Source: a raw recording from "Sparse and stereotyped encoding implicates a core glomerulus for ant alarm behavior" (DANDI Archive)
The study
The authors image the antennal lobe, the brain's first smell centre, in living clonal raider ants (Ooceraea biroi) to ask how alarm pheromones are represented across its glomeruli and how alike this is between individuals. Odours are alarm pheromones, general odorants or paraffin oil (negative control).

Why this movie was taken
It is one of many single-odour trials, from the one-sided alarm pheromone set; it was not chosen for what it shows. A worker, 98-104 days into adulthood, expresses GCaMP6s in olfactory sensory neurons, whose axons end in the glomeruli (brighter when calcium rises). The alarm pheromone 4-methyl-3-heptanone (0.75%) is given from 2.3 to 7.3 s. Right antennal lobe; up is lateral, right is anterior, but the picture may be rotated or mirrored. Left: fluorescence, dim planes brightened. Right: rise over the first two volumes, black 0% or less to white +150%; falls are not shown, and movement or depth drift can cause speckle, patches or bright edges. Two-photon, maximum projection of 8 of 33 planes (35-140 µm deep), so depths overlap. Sideways shifts corrected; depth drift and bleaching not. 40 volumes, about 1.2 s apart, 0-47.18 s; 0.385 µm per pixel.

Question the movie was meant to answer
Does calcium in the sensory axons change around the odour, and if so where, when and for how long?

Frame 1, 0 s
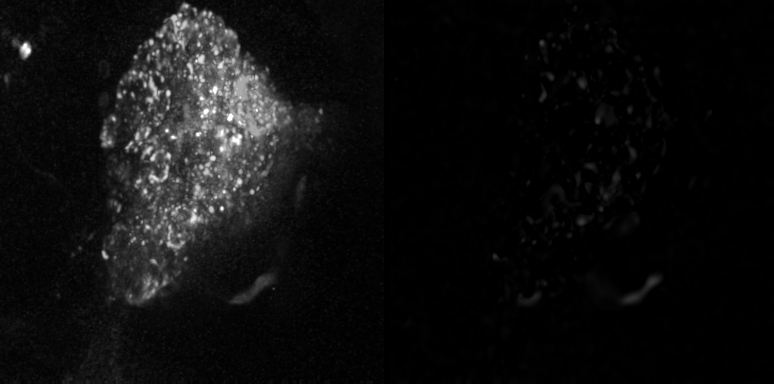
The olfactory sensory neurons of this worker are at rest before the odour arrives, and their axon terminals already outline the antennal lobe. The cell bodies sit in the antenna; their axons enter the lobe and end in glomeruli, where they synapse onto projection neurons and local interneurons. In insects generally, axons sharing a receptor converge on the same glomerulus, and clonal raider ants have about 500 glomeruli, so an odour becomes a spatial pattern of active glomeruli. When receptors bind an odorant, spikes reach the terminals, calcium channels open, and GCaMP6s brightens; its slow decay outlasts the spikes.

Baseline GCaMP6s fills the lobe as dense puncta and some rings, probably axon swellings and terminals lining glomerular rims, and the lobe tapers anteriorly where the antennal nerve probably enters. This brightness partly reflects how much sensor each axon holds, so it does not by itself mark activity.

No glomerulus stands out in the rise signal. The faint scattered flecks, and a curved streak outside the lobe, fit noise or slight movement between the two baseline volumes, although weak spontaneous firing cannot be excluded. The coming pulse of 4-methyl-3-heptanone will test whether this alarm pheromone recruits a few glomeruli or many, and for how long.

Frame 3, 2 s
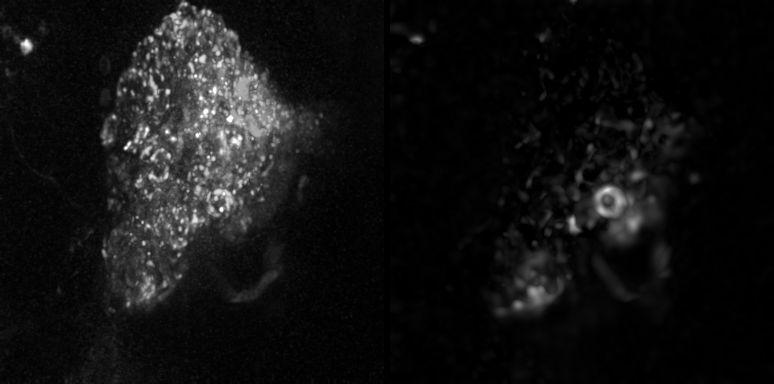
The alarm pheromone has probably begun to drive a small subset of olfactory sensory neurons. After two quiet volumes, calcium rises abruptly in a few places just as the odour starts. The clearest is one glomerulus near the medial-anterior margin, if the stated orientation holds. Its rim now stands out in GCaMP6s fluorescence while its centre stays weaker. A ring fits sensory terminals packed around the glomerular rim, as in honeybees, where these axons mostly supply the outer layer and the core is left to other neurites.

A diffuse patch beside this ring and a broader patch at the lobe's posterior-medial tip also brighten. These may be further glomeruli, blurred by depth or overlapping in projection. Most of the lateral lobe shows only fine speckle, so recruitment looks sparse so far.

The streak outside the lobe has also changed shape, so some movement is present; the patches are therefore less certain than the well-formed ring. Persistence through the pulse would support true activation.

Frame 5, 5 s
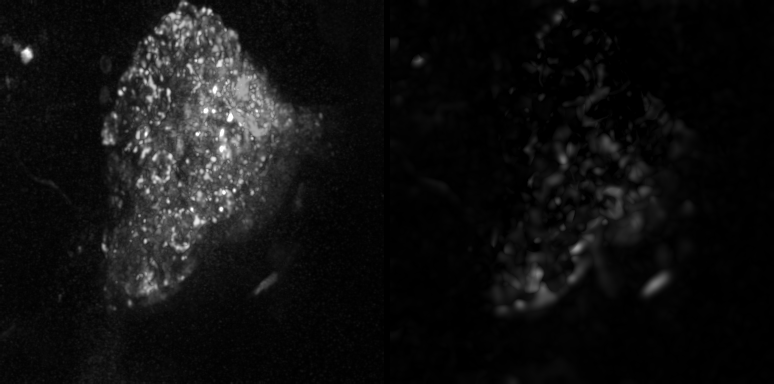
The alarm pheromone is still present, yet the apparent response of the sensory terminals drops steeply within one volume, and the likeliest cause is that the brain shifted in depth. At 4 s the ring-shaped glomerulus was almost as bright as at 2 s, its rim about 72% above baseline, with the diffuse patch beside it, and the posterior-medial tip briefly strengthened. By 5 s the rim's rise is only about 26%, its closed outline has gone from the GCaMP6s fluorescence, and the tip has faded to patches and a strip along the medial edge.

Receptor adaptation or presynaptic inhibition could weaken the axons' calcium entry during a pulse, but a fall to about a third in 1.2 s would be fast for GCaMP6s. The curved structure outside the lobe shrinks to a short bar at the same moment, and the lobe's puncta rearrange, which supports movement.

Two consecutive volumes with the same closed rim, before this shift, fit real activation at odour onset. Its reappearance would help separate movement from true decay.

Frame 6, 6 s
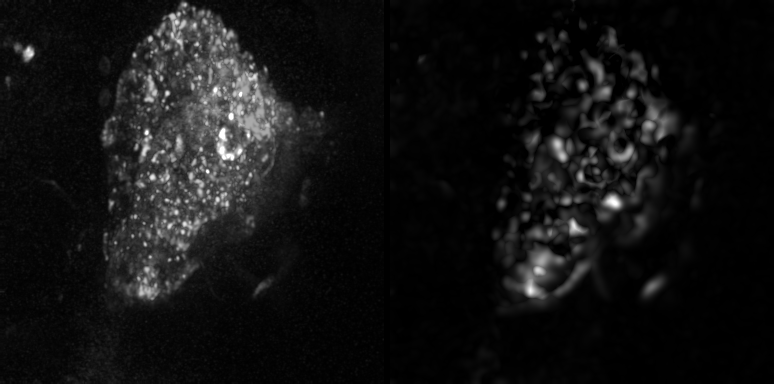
The brain is still shifting in depth while the alarm pheromone is on, so a new calcium response in the sensory axons cannot be read from this volume. Two rim-like glomeruli seen at 5 s, in the middle and posterior-medial parts of the lobe, have gone from the GCaMP6s fluorescence, and the puncta are rearranged throughout. Rises now appear as small patches and arcs across most of the lobe, as expected when densely packed terminals move past one another; true broad recruitment would more likely light whole glomeruli.

A bright ring-shaped glomerulus now stands out in the anterior interior, away from the medial margin where the earlier ring lay. Its rise is only a partial crescent, so it is probably a sensor-rich glomerulus brought into view, not the first ring returning, though odour-driven calcium could add to it.

The posterior-medial tip strengthens again. Its recurrence makes it a possible response, but the strip along its edge suggests displacement there too.

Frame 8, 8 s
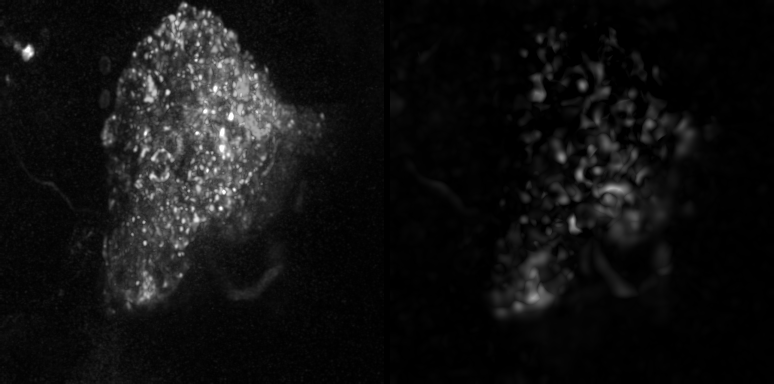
The antennal lobe is probably moving back toward an earlier depth just as the alarm pheromone ends, so the fading rise cannot be read simply as sensory axons falling silent. Little settles at 7 s, although the anterior interior ring already loses its closed outline. By 8 s a rim-like glomerulus is visible again in mid-lobe GCaMP6s, the bright strip along the medial edge is gone, and the curved structure outside the lobe has lengthened again. Rises weaken over most of the lobe together, whereas calcium clearance would be expected to spare the resting pattern of terminals.

Two places keep some signal. The posterior-medial tip stays raised, though weaker, and an arc with a diffuse patch beside it appears at the medial margin. The arc may be part of the first ring's rim returning to view with leftover calcium, but incomplete realignment could also draw such an edge. If these places outlast the speckle and then decay smoothly, a real response becomes more likely.

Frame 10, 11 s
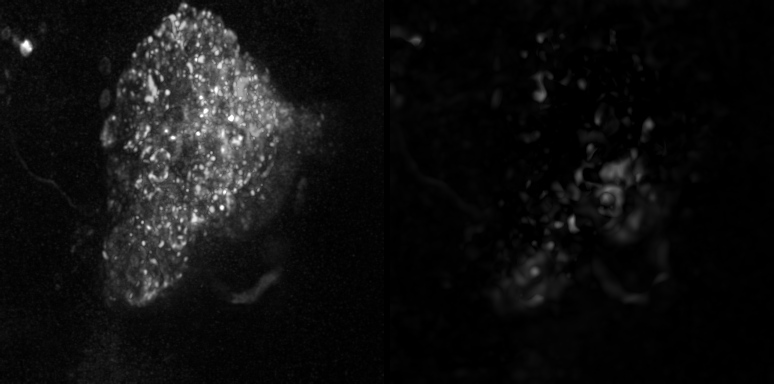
About four seconds after the alarm pheromone ended, sensory axons of the first responding glomerulus near the medial-anterior margin probably still hold raised calcium. The lobe stays displaced at 10 s, with the arc broken into patches. By 11 s the brain has returned close to its depth at odour onset: speckle drops sharply across the lateral and anterior lobe, mid-lobe rims sharpen in GCaMP6s fluorescence, and the puncta around the ring match those at 2 s closely. A ring-shaped rise then appears where the arc lay, with a new compact patch on its lateral side and the diffuse patch still on its medial side.

Because the surrounding tissue matches so well, the ring's disappearance at 5 s was probably mostly displacement, and its return supports real activation. Its rim is now about 30% above baseline, against 74% at 2 s, so roughly half the response may remain. Calcium this late could reflect continued firing, lingering odour or slow GCaMP6s decay. A small remaining depth error could still contribute, since the structure outside the lobe also shows a faint rise.

The posterior-medial tip fades as alignment improves, so displacement probably supplied much of its earlier signal, although calcium decay could also have contributed.

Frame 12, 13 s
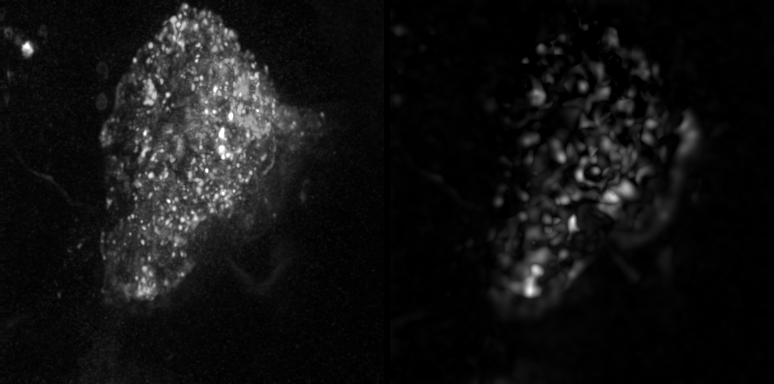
The sensory axons near the medial-anterior margin may still hold raised calcium about five seconds after the pheromone ended, but a new depth shift hides how it decays. At 12 s the first ring has a clearer outline, its lateral rim brightest, beside a stronger medial patch, while most of the lateral lobe stays quiet. Its overall rise, about 35%, is little different from 11 s. A rim-shaped rise in two successive volumes supports a lasting response in that glomerulus, as slow calcium clearance or some continued firing would give, and needs no renewed burst; better alignment probably sharpened the outline.

By 13 s the ring has broken into bright patches, and a smaller ring just posterior-lateral to it stands out again, in the same place as during the shift at 6-10 s. This is therefore probably a sensor-rich rim displaced into view, not a neighbouring glomerulus newly activated. Speckle spreads through the whole lobe, GCaMP6s puncta rearrange, and a curved band appears beyond the anterior-medial edge, all pointing to movement.

The posterior-medial tip strengthens again from 12 s, long after the odour. Its repeated coupling to displacement makes an odour response there less convincing.

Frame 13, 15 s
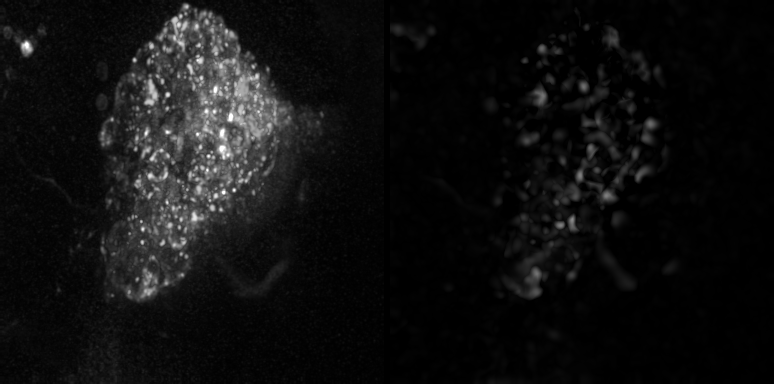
The brain is probably moving partway back toward its baseline depth, so the weaker rise across the lobe need not mean that sensory axons are falling silent. In one volume the speckle dims almost everywhere and the curved band beyond the anterior-medial edge vanishes. In GCaMP6s fluorescence, rim-like glomeruli reappear in mid-lobe and near the posterior-medial tip, while the curved structure outside the lobe lengthens. Such joint changes inside and outside the glomeruli fit displacement better than calcium clearance.

The first ring does not return. Near the medial-anterior margin, the bright patches shrink to one weaker spot with a faint diffuse patch medial to it, and the smaller ring breaks into rim fragments, making it less likely to be a separately activated glomerulus. More than seven seconds after the pheromone ended, residual calcium may be decaying here, but realignment is too incomplete to tell.

The posterior-medial tip weakens along with the speckle, again linking its signal to movement.

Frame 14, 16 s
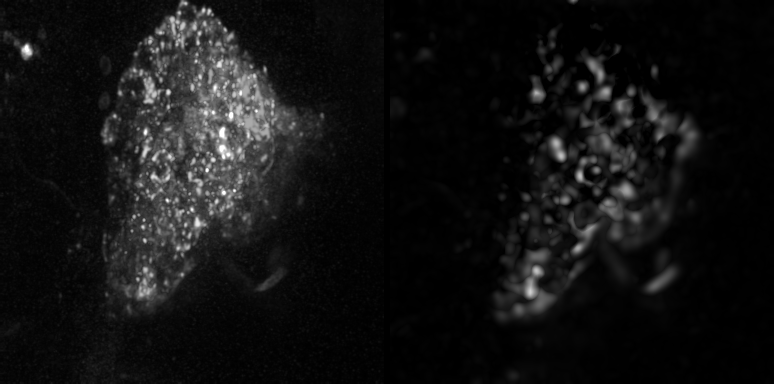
The antennal lobe is displaced in depth again more than eight seconds after the pheromone ended, so this renewed brightening is unlikely to be sensory axons firing afresh. The partial return at 15 s did not last. Within one volume, the curved band beyond the anterior-medial edge reappears, a strip lights along the medial edge toward the posterior-medial tip, and the curved structure outside the lobe shrinks to a bright bar, much as at 5 s. Tissue without glomeruli brightens along with the lobe, which calcium entry into odour-driven terminals would not explain. The repeated shifts could come from muscle contraction or haemolymph pumping, but neither is visible here.

One interior glomerulus shows a crescent-shaped rim with a spot inside, matching a loose ring of GCaMP6s puncta. It lies where the small ring stood at 6-10 s and 13 s, and it has strengthened with each displacement, so a shifted, sensor-rich rim is much likelier than a delayed response. Near the medial-anterior margin, the first ring is not recognisable, so its calcium decay cannot be followed. The posterior-medial tip strengthens with the shift once more.

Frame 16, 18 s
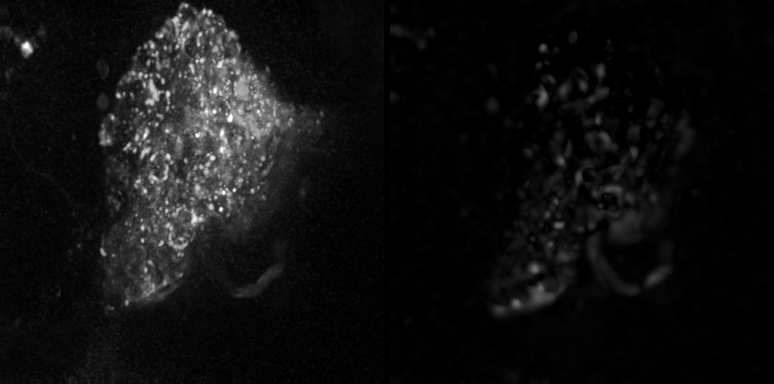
The brain is probably settling back toward its baseline depth, and as it does, a faint rim reappears near the medial-anterior margin, where the alarm pheromone seemed to activate the first glomerulus. The return has two steps: at 17 s the interior crescent and most speckle persist while the bar outside the lobe fades, then by 18 s rises fall across the lobe and the outside structure lengthens into a curve. In GCaMP6s fluorescence, a rim-like glomerulus sharpens toward the posterior-medial tip. The crescent breaks up with realignment, supporting a displaced rim over a delayed response.

The marginal rim has a dark centre and a diffuse patch on its medial side, as the first ring did, but is much weaker than at 12 s. Over ten seconds after the pulse, this could be a nearly spent response. However, the outside curve also still shows a rise, so residual displacement could draw the rim. The posterior-medial tip weakens to a few spots and an edge strip, again following movement.

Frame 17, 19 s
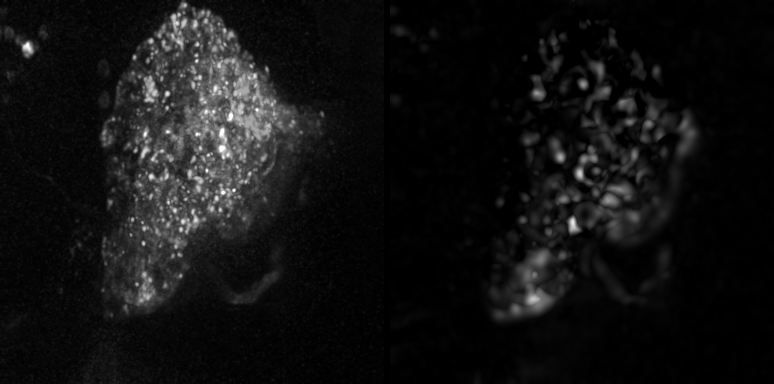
The antennal lobe has probably shifted again, nearly 12 seconds after the pheromone ended, so the renewed rise is better explained by displaced sensory terminals than by fresh firing. In one volume, rises strengthen through most of the lobe, the band beyond the anterior-medial edge reappears, and the rim-like glomerulus toward the posterior-medial tip is lost from GCaMP6s fluorescence. This time the curved structure outside the lobe stays long and its rise dims, so its length is not a simple gauge of depth; the brain may be tilting or moving unevenly.

An interior crescent with a spot inside returns, resembling the one at 16 s. Its recurrence with displacement again argues for a sensor-rich rim moving into view. At the medial-anterior margin, compact patches replace the faint rim, and a dim ring lies just posterior to them, so any remaining calcium from the odour response cannot be followed. The posterior-medial tip brightens broadly, as in earlier shifts.

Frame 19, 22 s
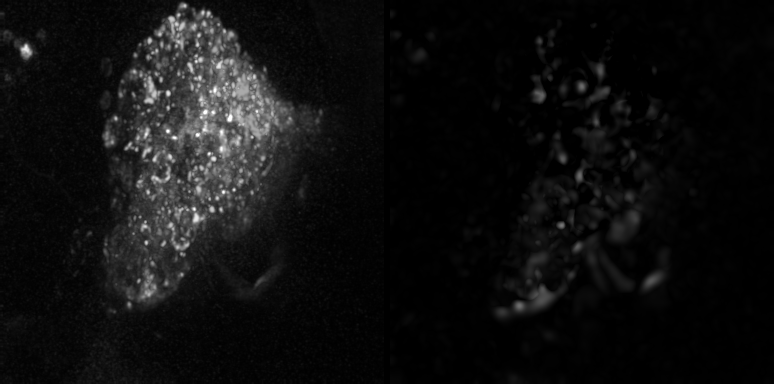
The sensory axons of the first responding glomerulus may now be back near resting calcium, almost 15 seconds after the pheromone ended. The lobe stays displaced at 21 s, with the interior crescent and the band beyond the anterior-medial edge still present. By 22 s it has moved back toward baseline: the band vanishes, the crescent shrinks to a fragment, and rim-like glomeruli reappear in GCaMP6s fluorescence in mid-lobe and toward the posterior-medial tip. The first ring does not return with them, whereas a faint rim did at 18 s. This fits a spent response, but tissue outside the lobe still shows a rise, so incomplete realignment could also hide it.

The diffuse patch at the medial margin nearly disappears at 21 s and is back at 22 s. Calcium decay would not do that without new firing, so displacement probably supplies much of it. The posterior-medial tip fades mainly to an edge strip, again following movement.

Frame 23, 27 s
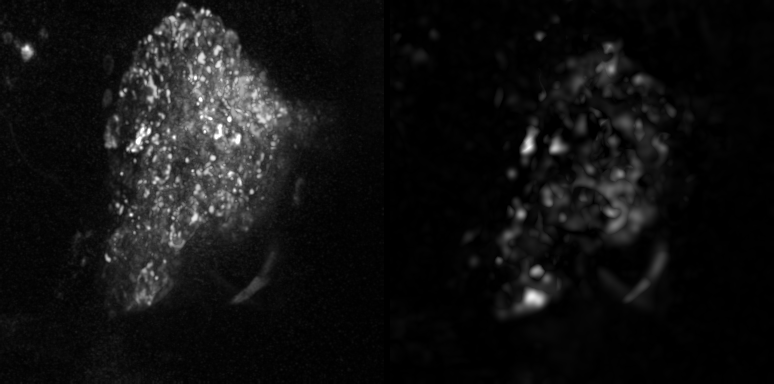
The antennal lobe probably drifts slowly in depth and then shifts abruptly, about 19 seconds after the pheromone ended, so the new rises are poor evidence for fresh firing of the sensory axons. Through 25 s most of the lateral lobe stays quiet, but the mid-lobe rim gradually fades from GCaMP6s fluorescence while a cluster of terminals at the posterior margin brightens. By 27 s that cluster and a neighbour stand out strongly, rises spread through the lobe, and the structure outside it, though still long, has changed to a V shape. Changes inside and outside the lobe together fit displacement, although true calcium in the posterior cluster cannot be excluded.

Near the medial-anterior margin, a compact patch, a small spot and the diffuse patch gather around a dark gap from 23 s and strengthen by 25 s. They may include the first ring's rim. However, GCaMP6s fluorescence at the ring's place stays within about 10% of its resting level from 23 to 27 s, so that glomerulus probably remains near rest, and drift is the likelier source of the patches.

The posterior-medial tip changes from a persistent edge strip to compact bright spots at 27 s, again with movement.

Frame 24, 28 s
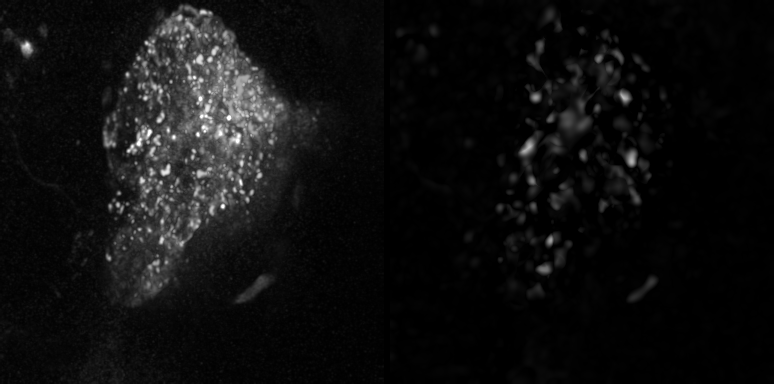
The antennal lobe makes another abrupt depth shift about 20 seconds after the pheromone ended, so the sensory axons' calcium cannot be followed through this volume. Near the medial-anterior margin, the crescent with a spot inside and the diffuse patch beside it disappear within about 1.2 s. Falling calcium should leave a fading GCaMP6s trace there, but scattered spots replace them across the lobe. New compact rises appear along the anterior margin, with a diffuse one in mid-lobe, while the posterior-margin cluster keeps one elongated patch and its neighbour is lost.

GCaMP6s fluorescence supports displacement: the puncta rearrange, the rim-like glomerulus at the posterior-medial tip is no longer clear, and the long V-shaped structure outside the lobe shrinks to a short bar. The tip's rise weakens this time, so its signal follows whichever tissue is in view, which further weakens the case for an odour response.

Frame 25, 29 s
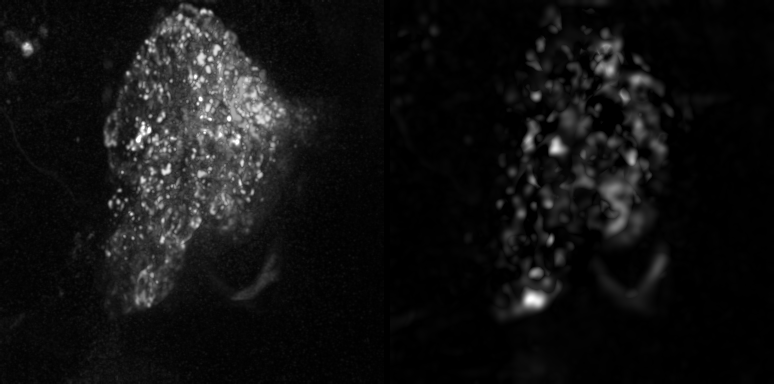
The antennal lobe probably shifts partway back in depth almost 22 seconds after the pheromone ended, so sensory terminals reappear rather than begin firing again. At the medial-anterior margin, tissue missing at 28 s fills in again in GCaMP6s fluorescence, and the rise there becomes curved bands around small dark gaps, with a diffuse patch on their medial side. Their loss and return within two volumes supports displacement over calcium decay. The bands may include rims of the first responding glomerulus, but their merged shape prevents a secure match.

The posterior-medial tip now shows a very strong compact rise where a rim-like glomerulus has returned to the GCaMP6s image. A sensor-rich glomerulus entering view is the likeliest cause, although spontaneous firing cannot be excluded. Outside the lobe, the short bar lengthens into a V-shaped structure that also shows a rise, so realignment is incomplete and any lasting odour response remains hidden.

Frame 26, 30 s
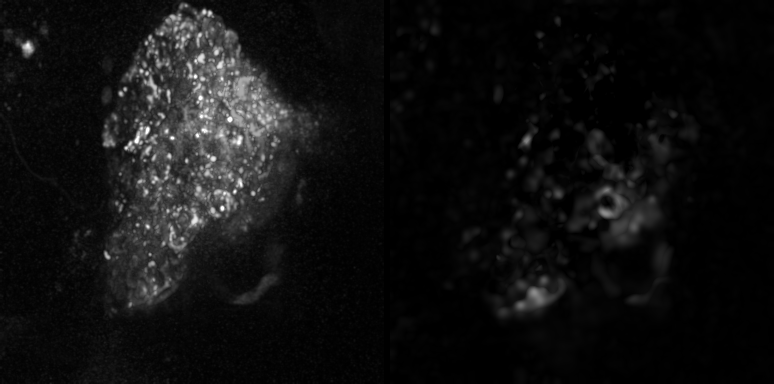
The antennal lobe has probably moved close to its baseline depth again, and with it a ring-shaped glomerulus reappears at the medial-anterior margin, about 23 seconds after the pheromone ended. In one volume the rises across the lateral and anterior lobe almost vanish, too widely and quickly for calcium clearance alone. The merged bands resolve into one rim with a dark core, with the diffuse patch still on its medial side; a rim of GCaMP6s puncta lies at the same place.

Its place and shape fit the first responding glomerulus. Its rim is about 34% above baseline, less than half of the 74% at 2 s. Since this place had been near its resting level at 22-25 s, the ring is not simply leftover calcium from the pulse. Either its axons fired again or, likelier after such large shifts, the depth now cuts more of its sensor-filled rim than the two baseline volumes did. The structure outside the lobe keeps a weak rise, so a small depth error is present.

The posterior-medial tip loses its rim-like glomerulus, and its compact rise breaks into weaker patches, again following displacement.

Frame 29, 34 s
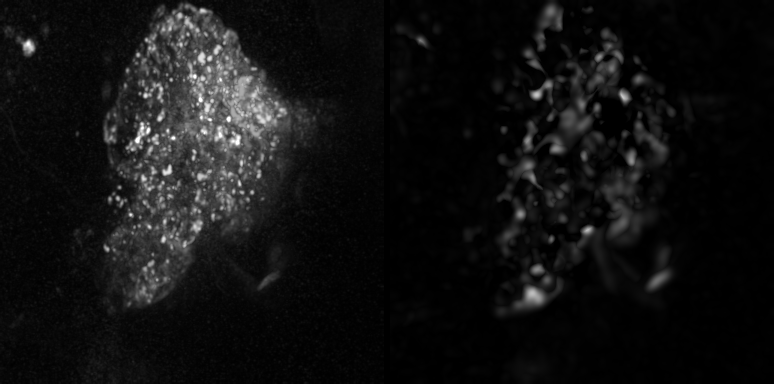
The sensory axons of the first responding glomerulus are probably near resting calcium by now, about 24 seconds after the pheromone ended. At 31 s the lobe seems better aligned with its baseline depth than at 30 s: rises fade almost everywhere, the posterior-medial tip nearly goes dark, and the rise of the marginal rim falls from about 34% to 8%, leaving a faint crescent, although its rim of GCaMP6s puncta stays in view. GCaMP6s rarely clears calcium that fast, so the ring at 30 s was probably drawn mainly by depth error. A bright rise beside a spot outside the lobe shows that alignment is still imperfect.

Displacement then returns. At 33 s the crescent and the tip strengthen together; by 34 s speckle fills the lobe, the marginal rim is lost from GCaMP6s fluorescence, and the outside curve shortens to a bar. The crescent's recovery therefore looks like moved terminals rather than renewed calcium entry.

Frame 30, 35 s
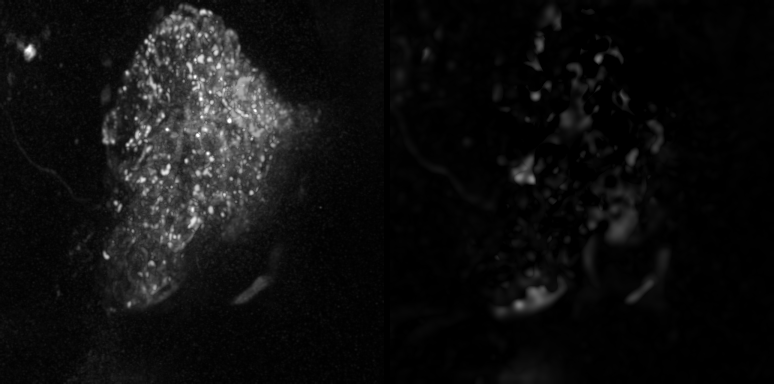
The antennal lobe is probably still out of its baseline depth nearly 28 seconds after the pheromone ended, but at a different depth from 34 s, so the weaker rise does not show sensory axons falling silent. Rises shrink across most of the lobe in one volume. Meanwhile, a thin curved fibre, perhaps a fine trachea or a neurite, becomes clear posterior to the lobe in both GCaMP6s fluorescence and the rise signal. The short bar outside the lobe also lengthens. A fibre beyond the glomeruli appearing this way is better explained by tissue entering view than by calcium entry into terminals.

At the posterior margin, a spiky patch becomes a compact cluster of bright lobes, probably a sensor-rich group of terminals brought into focus, although spontaneous firing is possible. The posterior-medial tip keeps bright spots along an edge strip, as in earlier displacements. Near the medial-anterior margin, only the diffuse patch persists; the first ring is not recognisable, so its return to rest cannot be checked here.

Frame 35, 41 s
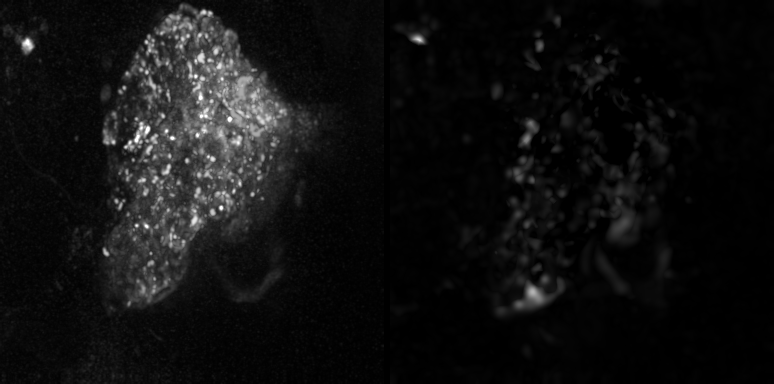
The antennal lobe keeps shifting in depth but settles into a steadier position by 40-41 s, about 34 seconds after the pheromone ended, and no clear odour response emerges from its sensory axons. At 36 s rises spread through the lobe and along its medial edge while the bar outside brightens and shortens, as in earlier displacements. From 39 s that bar is replaced by a long curve, and by 41 s rises have faded over most of the lateral and anterior lobe.

At the medial-anterior margin, a small hook beside the diffuse patch strengthens at 36 s, weakens at 38 s, returns at 40 s and fades again by 41 s. That is too erratic for simple calcium clearance. A rim of GCaMP6s puncta is in view there at 40-41 s, but it is much dimmer than at odour onset and no closed ring shows in the rise signal, which fits a glomerulus at rest.

The posterior-medial tip stays bright even as the lobe quietens, so here its signal no longer follows the speckle. Slow residual drift is likelier than a delayed odour response, since a spot outside the lobe also keeps its rise, but spontaneous firing there remains possible.

